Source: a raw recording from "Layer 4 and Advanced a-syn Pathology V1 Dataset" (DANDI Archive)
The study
Alpha-synuclein preformed fibrils, which seed Lewy-like aggregates, were injected into mouse primary visual cortex (V1), and neuronal calcium was imaged there in vivo to follow activity in layer 4 (3-6 months after injection) and, in other mice, at an advanced stage of pathology.

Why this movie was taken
It is one of many recordings and was not chosen for its content. It is a visual stimulation run (DG, read as drifting gratings) 5 months after injection in a live Scnn1a-Cre:GCaMP8s mouse; whether it received fibrils or was a control is not stated. Two-photon GCaMP8s, mainly in layer 4 excitatory neurons, brightens when they fire and does not label aggregates. Left: fluorescence, fixed contrast. Right: same field, dF/F above each pixel's 30th percentile in this clip, 0% (black) to +97% (white); fine speckle is noise, embossed edges are motion. The clip lasts 59.6 s (150 frames, 0.4 s apart, each averaging 4 raw frames at 10 Hz), from raw frames 653-1252 of 1500, so brief events are blurred in time. Frames were rigidly aligned and smoothed. Stimulus times and scale are not recorded; the picture may be rotated or mirrored.

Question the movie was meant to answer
Which cells in this field change their calcium signal during the visual stimulation run, when, and how are those changes arranged in space and time?

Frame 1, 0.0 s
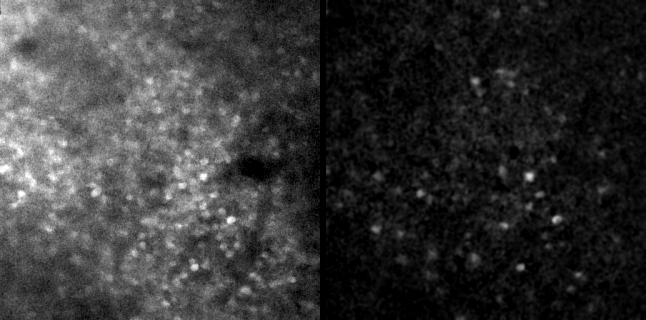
These are layer 4 excitatory neurons in the visual cortex of a live mouse, the main cortical target of visual thalamic input. When such a cell spikes, calcium enters through voltage-gated channels, and GCaMP8s binds it and brightens, then dims as calcium is cleared. In mouse V1, neighbouring neurons often prefer different grating orientations, so a drifting grating typically recruits scattered cells rather than a solid patch, and each new direction should engage a different subset. The wider study asks whether alpha-synuclein aggregation alters this activity. Aggregates are not labelled and this animal's treatment is not given, so the movie can show only the pattern of firing.

At this moment the population is sparsely active. Roughly a dozen compact, soma-sized spots stand above their own baseline, the strongest beside the dark gap and in the cell-rich region below it, with a smaller group farther above. Most other labelled cells sit near baseline, including many in the brightly fluorescent region at one edge, where resting brightness probably reflects indicator expression and neuropil more than current firing. The dark gap is probably a blood vessel or its shadow. With stimulus times missing, these cells could be responding to a grating or firing spontaneously.

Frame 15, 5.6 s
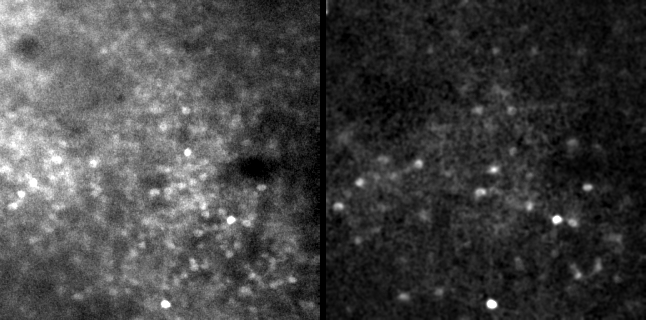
The active set of layer 4 cells turns over, then recruitment rises sharply. Most of the opening group decays by about 2-3 s, as expected when firing slows and calcium is cleared. One neuron near the gap switches on at 2.4 s, more than doubling its brightness above the surrounding neuropil within about 0.4 s, and holds that level, so it probably starts a long bout of firing; its dF/F looks small because its baseline estimate is high. A neuron at the bottom edge climbs from 3.6 s to a strong, sustained signal by 4.8 s, when a cell below the gap, active at the start, fires again.

By 5.6 s about a dozen separated neurons are raised, mostly different from the first set, several of them switching on within the same 0.4 s. A diffuse haze, about 16% above baseline, rises with them. It brightens nearly the whole labelled tissue but hardly the dark gap, and the fine structure stays the same, so it is probably calcium in axons and dendrites of the neuropil. Near-synchronous recruitment of scattered cells together with neuropil fits shared drive such as a new grating, but arousal could do the same.

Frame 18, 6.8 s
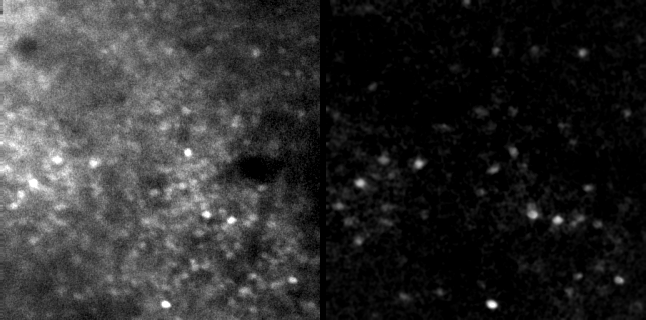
The shared rise breaks up as neurons follow separate time courses. Several cells recruited around 5.6 s, including the one just below the gap and two in the cell-rich region beside it, fade over about a second, as expected when spiking slows and calcium is cleared. The bottom-edge neuron stays strongly raised, and two neurons toward the bright edge hold their signal, so they probably keep firing.

Others join late: a cell far above the gap climbs from 6.0 s, and by 6.8 s one near the lower corner brightens, as does one in the cell-rich region, immediately beside a neuron that was raised earlier and is now dim. Such neighbours with different timing fit mixed tuning or response phase, though independent spontaneous firing would look similar.

The diffuse haze declines, then drops sharply between 6.4 and 6.8 s. The fine detail of the tissue does not change with it, so the drop is probably a fall in shared neuropil input rather than a shift of the imaged plane. The neurons that stay bright through it are therefore firing on after the shared drive has waned.

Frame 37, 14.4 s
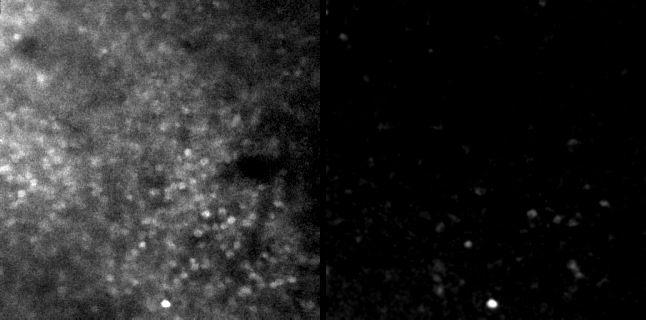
The layer 4 population recruits a second group about 4 s after the first, then quiets. A third neuron joins the active pair below the gap at 8.0 s, and the cell just below the gap that fired at 5.6 s fires again, peaking at 8.8 s. At 9.6 s two previously quiet neurons at the margin of the cell-rich region switch on together, as a diffuse patch of neuropil brightens around them. Their shared onset fits common input, perhaps a new grating. The upper falls to about half by 12.0 s and is gone by 13.6 s, while the lower holds most of its signal to 12 s and shows a small second rise at 14.0-14.4 s, probably because it kept spiking.

The neuron near the gap that switched on at 2.4 s declines from about 9 s and is back near its starting level by 12.4 s, so its raised state was one bout of roughly 9-10 s. The bottom-edge neuron dims by 12.0 s, is weak at 13.2 s and is strong again at 14.4 s, so its firing now looks like repeated bouts.

Field-wide haze, highest near 5.6, 9 and 13 s with falls between, begins to look paced at about 4 s, as neuropil following a repeated stimulus might. Streaking at 13.2-13.6 s suggests some movement, so weak cells seen only then are uncertain.

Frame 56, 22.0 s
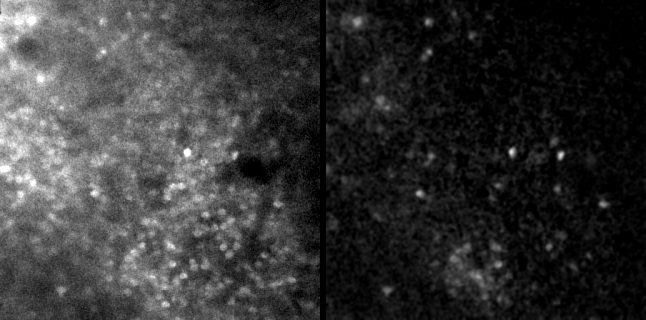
The layer 4 population falls almost silent, then a largely new set of neurons is recruited. Most active cells return to baseline by 15.6 s, when the neuropil also reaches its lowest level so far, so cells and their surrounding processes lose drive together. The bottom-edge neuron dims more slowly, staying weakly raised until about 18.4 s, which probably reflects tapering spikes because GCaMP8s itself decays faster than this.

A few neurons restart at 18.4 s, including one in the sparser region toward the bright edge, which weakens at 19.6 s and strengthens again by 20.8 s. A cell at the gap margin is strongly raised from 20.4 s. At 21.6 s the neuron near the gap that fired from 2.4 to about 12 s, and was then quiet for about 9 s, abruptly switches on again, so it alternates between long silent and long active states. A neuron beyond the gap and several near the bright corner are also raised by 22.0 s. This staggered recruitment fits shared drive with different tuning or response phase, though arousal remains possible.

From 20.4 s, cells at the lower cell-rich margin rise within a diffuse patch that exceeds the rest of the field by 10-15% and persists at 22.0 s. Because the rise is confined to this patch, local dendrites and axons were probably active together.

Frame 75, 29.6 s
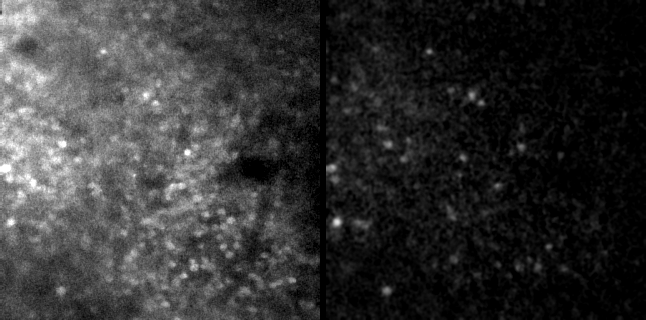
The layer 4 population hands activity over again, this time gradually. The cell beyond the gap peaks at 22.4 s and fades by about 27 s, while the gap-margin neuron dips at 23.6-24.4 s, flares at 25.6 s and then fades, so it probably fired two bouts. The neuron near the gap that switched on at 21.6 s stays strongly raised to 29.6 s, continuing its long bout.

By 25.6 s an edge neuron and two upper cells have joined, and a mid-field neuron jumps to a strong signal by 26.4 s. The edge neuron stays raised to 29.6 s, one upper cell dims and recovers, and a close neighbour joins it by 27.2 s. A neuron low in the field toward the bright edge fires again at 28.4 s, while the bottom-edge neuron that was active early stays silent. The overlap fits broad tuning or staggered drive better than a single synchronous switch.

The lower diffuse patch fades by 22.8 s, brightens again from 24.4 to 26.0 s, about 4 s after its first rise, and is gone by 27.2 s. The gap-margin neuron's two bouts have similar spacing. Together with the wider haze, which rises and falls repeatedly, this suggests that cells and neuropil share a repeating input, probably the stimulus cycle.

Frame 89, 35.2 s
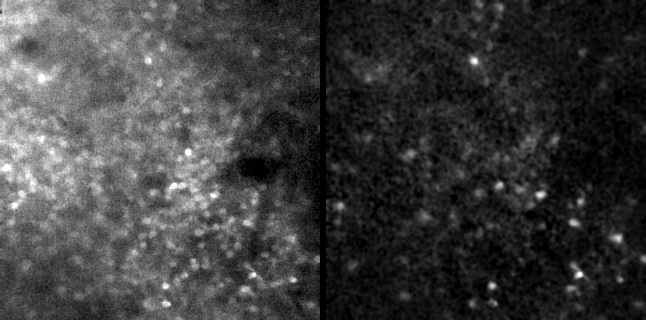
Firing in the layer 4 population shifts from scattered cells in the upper field and near the bright edge to a new set mostly below the gap. The upper pair and the low neuron toward the bright edge return near baseline by 31.6 s, and the edge neuron fades more gradually. Meanwhile a neuron immediately beside the long-bout cell near the gap flares at 30.4 s and declines over several seconds, just as that cell loses most of its raised signal by 32.0 s and only partly recovers from 34.0 s. Its second bout thus also lasted roughly 8-10 s, and the opposite timing of the two neighbours again fits different inputs or tuning.

Recruitment below the gap is staggered: a lower-corner neuron is strongly raised by 31.6 s, a cell just below the gap peaks around 32 s, and others join from 33.2 s. By 35.2 s several are active together, and an upper neuron, faint at 33.2 s, is strongly raised. Successive stimulus phases or directions with mixed tuning could produce this sequence.

Field-wide haze rises again by 35.2 s without a change in the tissue's fine structure, so it is probably renewed neuropil activity accompanying the larger active set.

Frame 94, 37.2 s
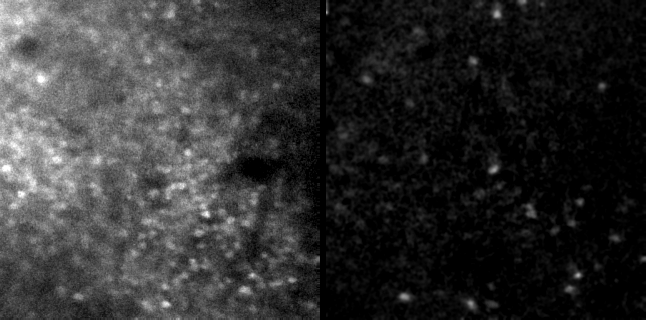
The layer 4 population moves out of its below-gap burst as another staggered set takes over. The upper neuron stays strong to 35.6 s, drops sharply by 36.0 s, then fades slowly, so it probably kept spiking weakly. Two cells just below the gap are much weaker by 36.8 s. A neuron lower in the field below the gap, distinct from the lower-corner cell active at 31.6 s, peaks at 35.6-36.0 s as one of the strongest signals so far and then declines, with a close neighbour joining it around 36.0 s.

A neuron near the long-bout cell rises from 36.0 s, peaks at 36.4 s and remains raised, while the long-bout cell itself loses its partial recovery. Adjoining cells in the cell-rich region brighten as earlier-active cells beside them fade. Cells at the upper edge, far above the gap and along the bottom edge also join. This scattered replacement fits a change in stimulus phase or direction.

Field-wide haze falls, most abruptly by 37.2 s, probably as shared neuropil input wanes; this makes the late dimming of cells look larger than it is. Cells that rise against it are more securely firing.

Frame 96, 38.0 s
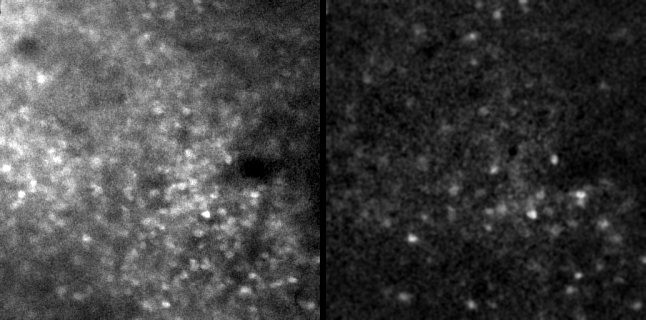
The layer 4 population brings in another set near the gap as the cells elsewhere fade. In the cell-rich region, one neuron, already weakly raised, brightens at 37.6 s and stays strong. A cell toward the bright-edge side appears at 37.6 s and strengthens by 38.0 s, so these two rises probably reflect renewed or new spiking. Just below the gap a weak signal grows, then by 38.0 s a brighter spot appears beside it, probably a second neuron joining its neighbour. A gap-margin cell also appears only at 38.0 s.

Meanwhile the upper-edge, far-upper and bottom-edge neurons dim, consistent with declining spiking and calcium clearance. The long-bout neuron near the gap has fallen below its usual level and stands out as dark against its brighter surroundings, so it is in a quiet state while neighbours are recruited. This clustered recruitment could reflect a new stimulus phase or shared local input.

Field-wide haze returns from 37.6 s, with unchanged fine structure, and so probably reflects renewed neuropil drive arriving with these onsets. The cells seen only at 38.0 s are less certain because they rest on a single time point.

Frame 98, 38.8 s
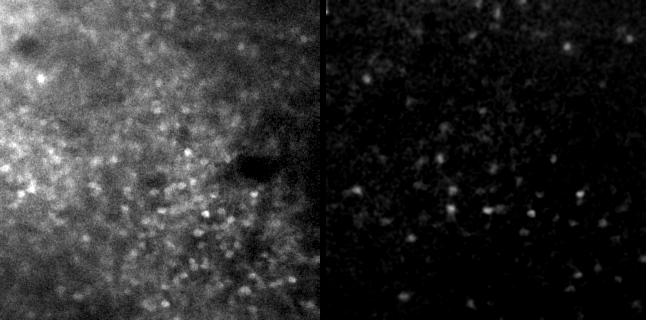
The layer 4 population lets the set near the gap wind down while firing is recruited at separate sites, several toward the bright edge. The gap-margin cell and the brighter cell just below the gap persist, making them more secure as neurons than at 38.0 s alone. The former fades by 38.8 s, while the latter peaks at 38.4 s and then dims, as does the strong neuron in the cell-rich region.

Another neuron there flares at 38.4 s and stays raised, beside a weaker neighbour. By 38.8 s a cell farther toward the bright edge strengthens, with others above it and near the upper margin. Staggered drive onto differently tuned cells could explain this, though spontaneous firing remains possible.

The long-bout neuron near the gap, quiet at 38.0 s, brightens at 38.4 s and again by 38.8 s, so it is probably starting a new bout. It does so while field-wide haze collapses, which separates its firing from the shared neuropil signal. The fall in haze also lowers every cell's apparent dF/F, so small dimmings are not secure spiking changes.

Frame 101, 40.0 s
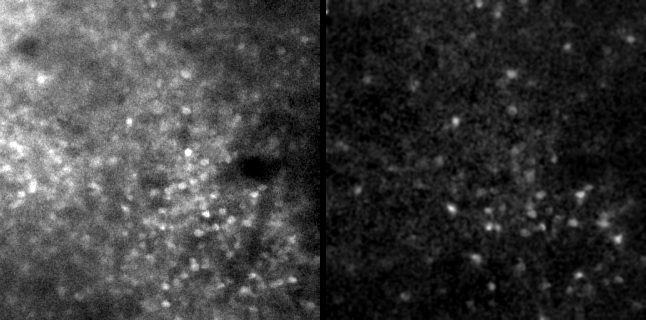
The layer 4 population passes through a brief lull, then recruits a new, widely scattered set. Most cells toward the bright edge and in the cell-rich region weaken by 39.2 s, as expected when spiking slows, though the neuron just below the gap stays raised throughout, so it probably keeps firing. The long-bout neuron near the gap is fully raised again by 39.2 s.

Recruitment is staggered. A cell far above the gap and one toward the lower corner are faint at 39.2 s and climb through 39.6 s, the latter becoming strong by 40.0 s. An adjacent pair in the cell-rich region appears weakly at 39.6 s and strengthens as a neuron just above it fades, while a cell nearer the bright edge dips and rebounds, suggesting renewed spiking. An upper neuron flares abruptly at 40.0 s. A new stimulus phase or direction could recruit such a mixture.

Field-wide haze rises again from 39.6 s as these cells switch on, which fits neuropil drive shared with them, from the stimulus or from arousal. Weaker cells seen only at 40.0 s remain uncertain.

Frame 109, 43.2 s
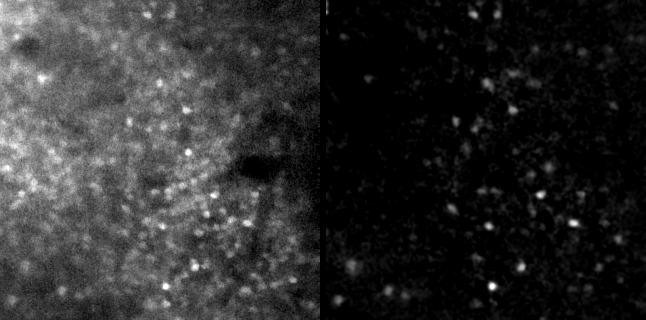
The layer 4 population moves from a loose, scattered set to a strongly co-active group below the gap. The cell just below the gap and one in the cell-rich region fade from about 41 s, while a neighbour below the gap strengthens and stays raised to 43.2 s, so it probably keeps spiking. Two neurons in the lower field jump together at 41.6 s, as two upper-edge cells brighten, and another below the gap becomes strong by 42.0 s. This near-synchronous onset at distant sites fits shared drive, perhaps a new grating, better than purely local spread, though arousal remains possible. The number of active cells is now two to three times that in the first 20 s, so the population as a whole has become more excitable or more strongly driven.

The upper neuron seen at 40.0 s dips at 40.4 s, recovers by 41.6 s and stays raised, making it a more secure, active cell. The long-bout neuron near the gap holds its raised level steadily.

Field-wide haze collapses at 43.2 s, probably as shared neuropil input wanes, yet the strongest somata stand clear of it, so their firing is more secure.

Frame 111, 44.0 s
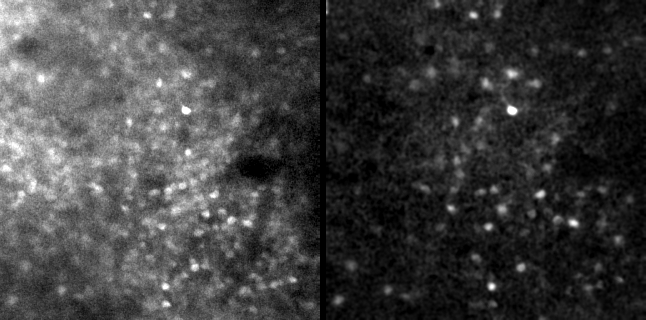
The layer 4 population keeps its below-gap group active while firing builds in the upper field. An upper neuron, already moderately raised at 43.2 s, climbs through 43.6 s to the strongest signal in the field by 44.0 s, and its raw fluorescence rises too, so it is probably firing a burst of spikes. A faint, thin process curves away from its soma at 44.0 s, probably a dendrite, which calcium could enter as spikes travel back into it. The neuron above it and another beside that one strengthen over the same steps, while a third nearby changes little, fitting partly shared drive with different tuning.

Two neurons below the gap stay strongly raised, probably still spiking, and one in the cell-rich region joins them. The co-active pair in the lower field weakens as its firing tapers.

Field-wide haze returns from 0% to 13% between 43.2 and 44.0 s as the upper cells fire, so it probably reports neuropil activity driven together with them. A small spot in the upper field lags behind its surroundings and looks dark, but it brightens with the haze rather than against it.

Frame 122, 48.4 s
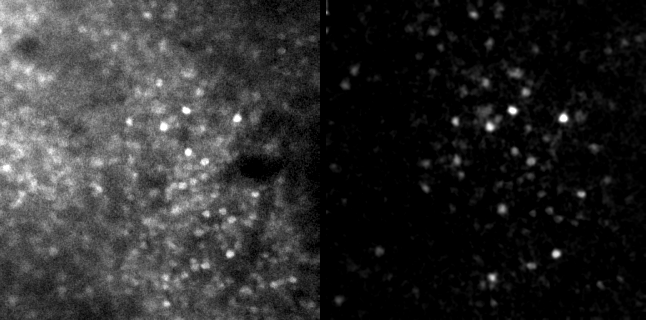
The layer 4 population shifts its strongest firing from below the gap into the upper field. The dominant upper neuron stays intensely raised for over 4 s, too long for GCaMP8s decay alone, so it probably keeps spiking. The strong pair below the gap fades by 45.6 s, while three cells toward the bright edge flare around 44.8 s and then weaken.

Two neurons near the dominant cell strengthen by 46.8 s; the closer one stays strong, but the other declines by 48.4 s. A previously quiet neuron above the gap jumps between 46.4 and 46.8 s, together with one in the lower field, and by 47.2 s the cell just below the gap that fired around 38-42 s joins them. All three remain raised to 48.4 s. Such distant co-recruitment fits shared drive, perhaps a new grating, though arousal remains possible.

A local haze surrounds the active upper cells from 46.4 s, probably their dendrites and local axons, before haze across the field collapses by 48.4 s. The cells keep their signal through that collapse, so their firing outlasts the shared neuropil activity. The thin process seen at 44.0 s is unclear by 45.6 s despite its bright soma, so calling it a dendrite is less secure.

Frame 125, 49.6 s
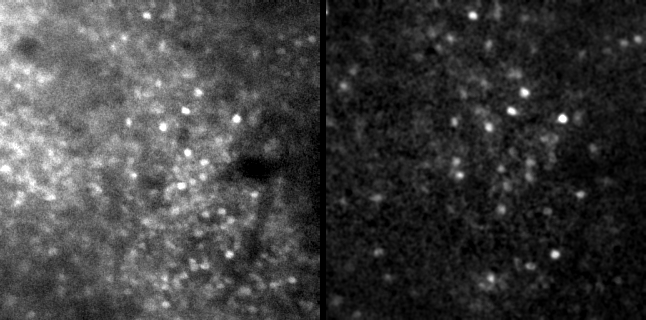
The layer 4 population adds several neurons to its active upper-field set instead of replacing it. A neuron just above the strong upper pair, only moderately raised at 48.4 s, strengthens by 49.2 s and holds, while an upper-edge cell climbs more gradually over the same steps. Both also brighten in raw fluorescence, so new spiking is likely. The strong pair stays raised, but its lower member dims by 49.6 s as its firing probably tapers. The neuron above the gap and its distant lower-field partner remain strong, so their co-activity has now lasted about 3 s, which favours sustained drive over one brief burst.

In the mid-field, the lower of two adjoining cells brightens by 49.6 s while its neighbour changes little. At 49.2 s two cells in the dim tissue at the edge far above the gap switch on together; one jumps by about half its baseline and holds at 49.6 s, so they are probably firing neurons that look faint only because their tissue is dim. Their onset coincides with the upper-field rise, which fits input shared across the field.

Haze returns from 48.8 s with these onsets, again fitting neuropil driven alongside the cells.

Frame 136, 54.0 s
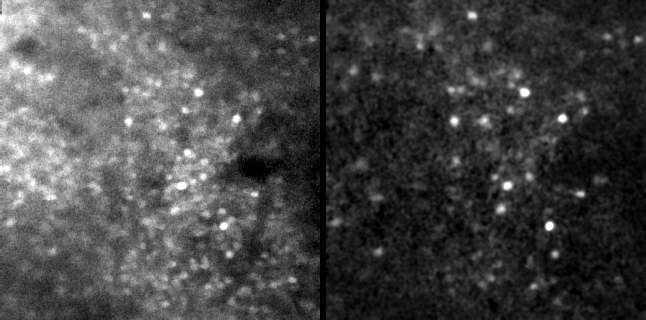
The layer 4 population lets its strong upper pair taper off while firing builds in the cell-rich region and below the gap. The lower member of the pair fades mostly after 50.4 s and the other more slowly, but the neuron just above them holds its signal and is strong at 54.0 s, so it probably keeps spiking. The neuron above the gap also stays raised, now for about 7 s, while its lower-field partner is markedly dimmer by 54.0 s. The cell just below the gap that joined them at 47.2 s climbs to one of the strongest signals in the field at 52.0 s and then falls by half by 54.0 s. Their near-shared onset therefore did not mean identical drive.

Recruitment is staggered. A cell-rich neuron jumps by 50.4 s and stays strong, a neighbour nearer the gap is raised from 51.2 to 53.2 s, and a neuron toward the bright edge strengthens by 52.0 s. Farther below the gap, one cell brightens at 52.0 s, dips, then surges at 54.0 s, suggesting two bouts. Mixed tuning or stimulus phase could explain this, as could spontaneous firing.

Haze rises strongly at 53.6-54.0 s, probably a surge of neuropil input, so weak upper cells appearing within it are uncertain.

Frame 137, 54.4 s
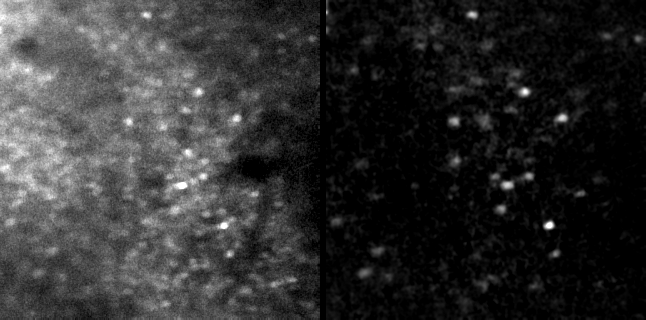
The layer 4 population keeps most of its active set, and the near-uniform dimming over this 0.4 s step is mainly a loss of the shared background rather than a general fall in somatic firing. Field-wide haze drops from 17% to 2%, while the neuron above the gap, the one near the upper pair and the strong cell below the gap keep nearly the same signal relative to their surroundings, consistent with continued spiking or slow calcium clearance. Shared neuropil input probably wanes here as it did at earlier collapses. The somata also look stretched sideways, so tissue movement blurs this frame.

Against this drop, the two neurons flanking the strong cell-rich cell hold their signal, as does a mid-field cell toward the bright edge, so their activity is more secure. A neuron in the lower field toward the bright edge newly appears, possibly starting to fire, but one blurred frame cannot establish that. The weak upper cells doubted at 54.0 s mostly fade with the haze, leaving them unconfirmed as spiking neurons.

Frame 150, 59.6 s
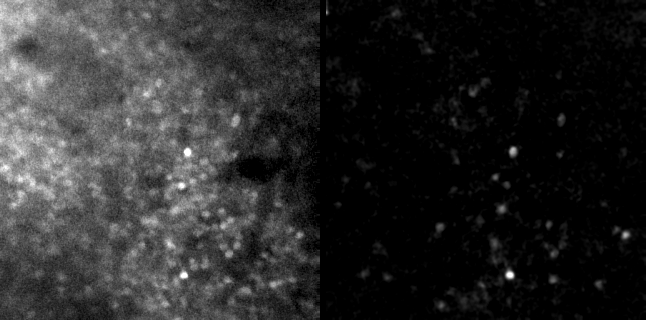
The layer 4 population lets its long-active set wind down and ends the clip with a sparse new one. The upper neuron and the one above the gap weaken from 55.2 s and are near baseline by 58.8 s, so their prolonged firing probably tapers. The strong cell below the gap fires on to about 56.0 s, then loses half its signal by 57.2 s, and the strong cell-rich neuron fades over a similar period.

Just above that neuron, the long-bout cell, already raised since 38.8 s, brightens a little further at 56.0-56.8 s and remains so to the end, its longest bout in the clip. After a near-lull at 58.0 s, three separated lower-field neurons switch on together at 58.4 s: one below the cell-rich region, which stays strong in dF/F and raw brightness, one beside it that soon weakens, and one toward the lower corner, which keeps climbing. A weakly active cell-rich neuron rebounds at the same moment. This synchronous onset at separate sites fits shared input such as a new grating, though spontaneous or arousal-linked firing is possible.

The lower-field neuron toward the bright edge, doubtful at 54.4 s, stays raised for several seconds and peaks at 57.2 s, so it was probably firing.

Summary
Layer 4 excitatory neurons receive visual thalamic input and local recurrent input. Spiking admits calcium, which GCaMP8s reports, and the signal falls as spiking slows and calcium is cleared. In this clip the population fired sparsely and the active set kept changing, while its size rose and fell: about 8 of 158 detected active cells were raised at once in the first 20 s, about 15 at 34-40 s, about 28 at 40-54 s and about 10 at the end. A mostly new set was recruited near 5.6 s and another at 9.6 s, and activity almost ceased around 15.6 s. New cells near the gap, near the bright edge and within a diffuse lower patch were active by 22.0 s. Firing moved below the gap by 35.2 s, scattered at 36-40 s, and gathered below the gap again by 43.2 s. From 44.0 s it built in the upper field, where some neurons stayed raised for many seconds, then moved to the cell-rich region and below the gap by 54.0 s. A near-lull at 58.0 s gave way to a sparse set that switched on together at 58.4 s.

The diffuse signal between cells also rose and fell, with its strongest rhythm at 4.0 s in the same phase in both halves of the clip. It scaled with labelled tissue, barely altered the dark gap and left fine structure unchanged, so it is probably neuropil activity rather than repeated loss of focus. The same 4.0 s rhythm led another grating run of this mouse and was absent from its spontaneous run, which points to a stimulus cycle. In other mice, neuropil in V1 layer 2/3 follows moving gratings more reliably than single somata do [PMC5519560].

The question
Partly answered. The movie shows which stronger cells changed and when: separated somata around the gap and cell-rich region at 0.0 s, gap cells plus the lower patch at 22.0 s, scattered cells at 38.8 s, a strong upper group with a lower-field partner at 48.4 s, and a few mainly lower cells at 59.6 s. Active sets were usually intermingled with quiet neighbours, with looser regional shifts and no evident travelling wave. The number of active cells rose and fell with the neuropil, but cell onsets as a group were not significantly locked to the 4 s rhythm, so individual cells cannot be called grating responsive. Brief movement blurs a few frames, such as 13.6 and 54.4 s. Without stimulus times, no change can be assigned to a particular grating or tuning measured, and unknown treatment and unlabelled aggregates prevent any conclusion about pathology.

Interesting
1. One neuron near the gap alternates between long active and quiet states: on from 2.4 to about 12 s, off until 21.2 s, on from 21.6 to about 30 s, dim or intermediate to 38.0 s, and on from 38.8 s to the end. These bouts outlast the 4 s rhythm, so slow internal state, intrinsic bistability or a preferred stretch of the stimulus could drive them; impaired calcium handling is possible but less natural given the abrupt onsets. Longer recordings, targeted electrophysiology and later aggregate staining could separate these.

2. A neuron above the gap and a distant lower-field cell switch on together at 46.8 s, joined by a cell just below the gap by 47.2 s, but they fade at different times. They may share drive yet differ in adaptation or tuning. The timing is fairly secure; the link rests on one episode. Repeated trials with stimulus times and noise correlations would test it.

3. Lower cells and surrounding neuropil brighten together as a local patch at 20.4-22.4 s and again at 24.4-26.0 s, about 4 s apart. The rise exceeds the rest of the field, so local co-activation is likely, perhaps by retinotopic or phase-specific input. Stimulus times, volumetric imaging with a calcium-insensitive red marker, and running and pupil measurements would test this and separate stimulus drive from arousal and movement.

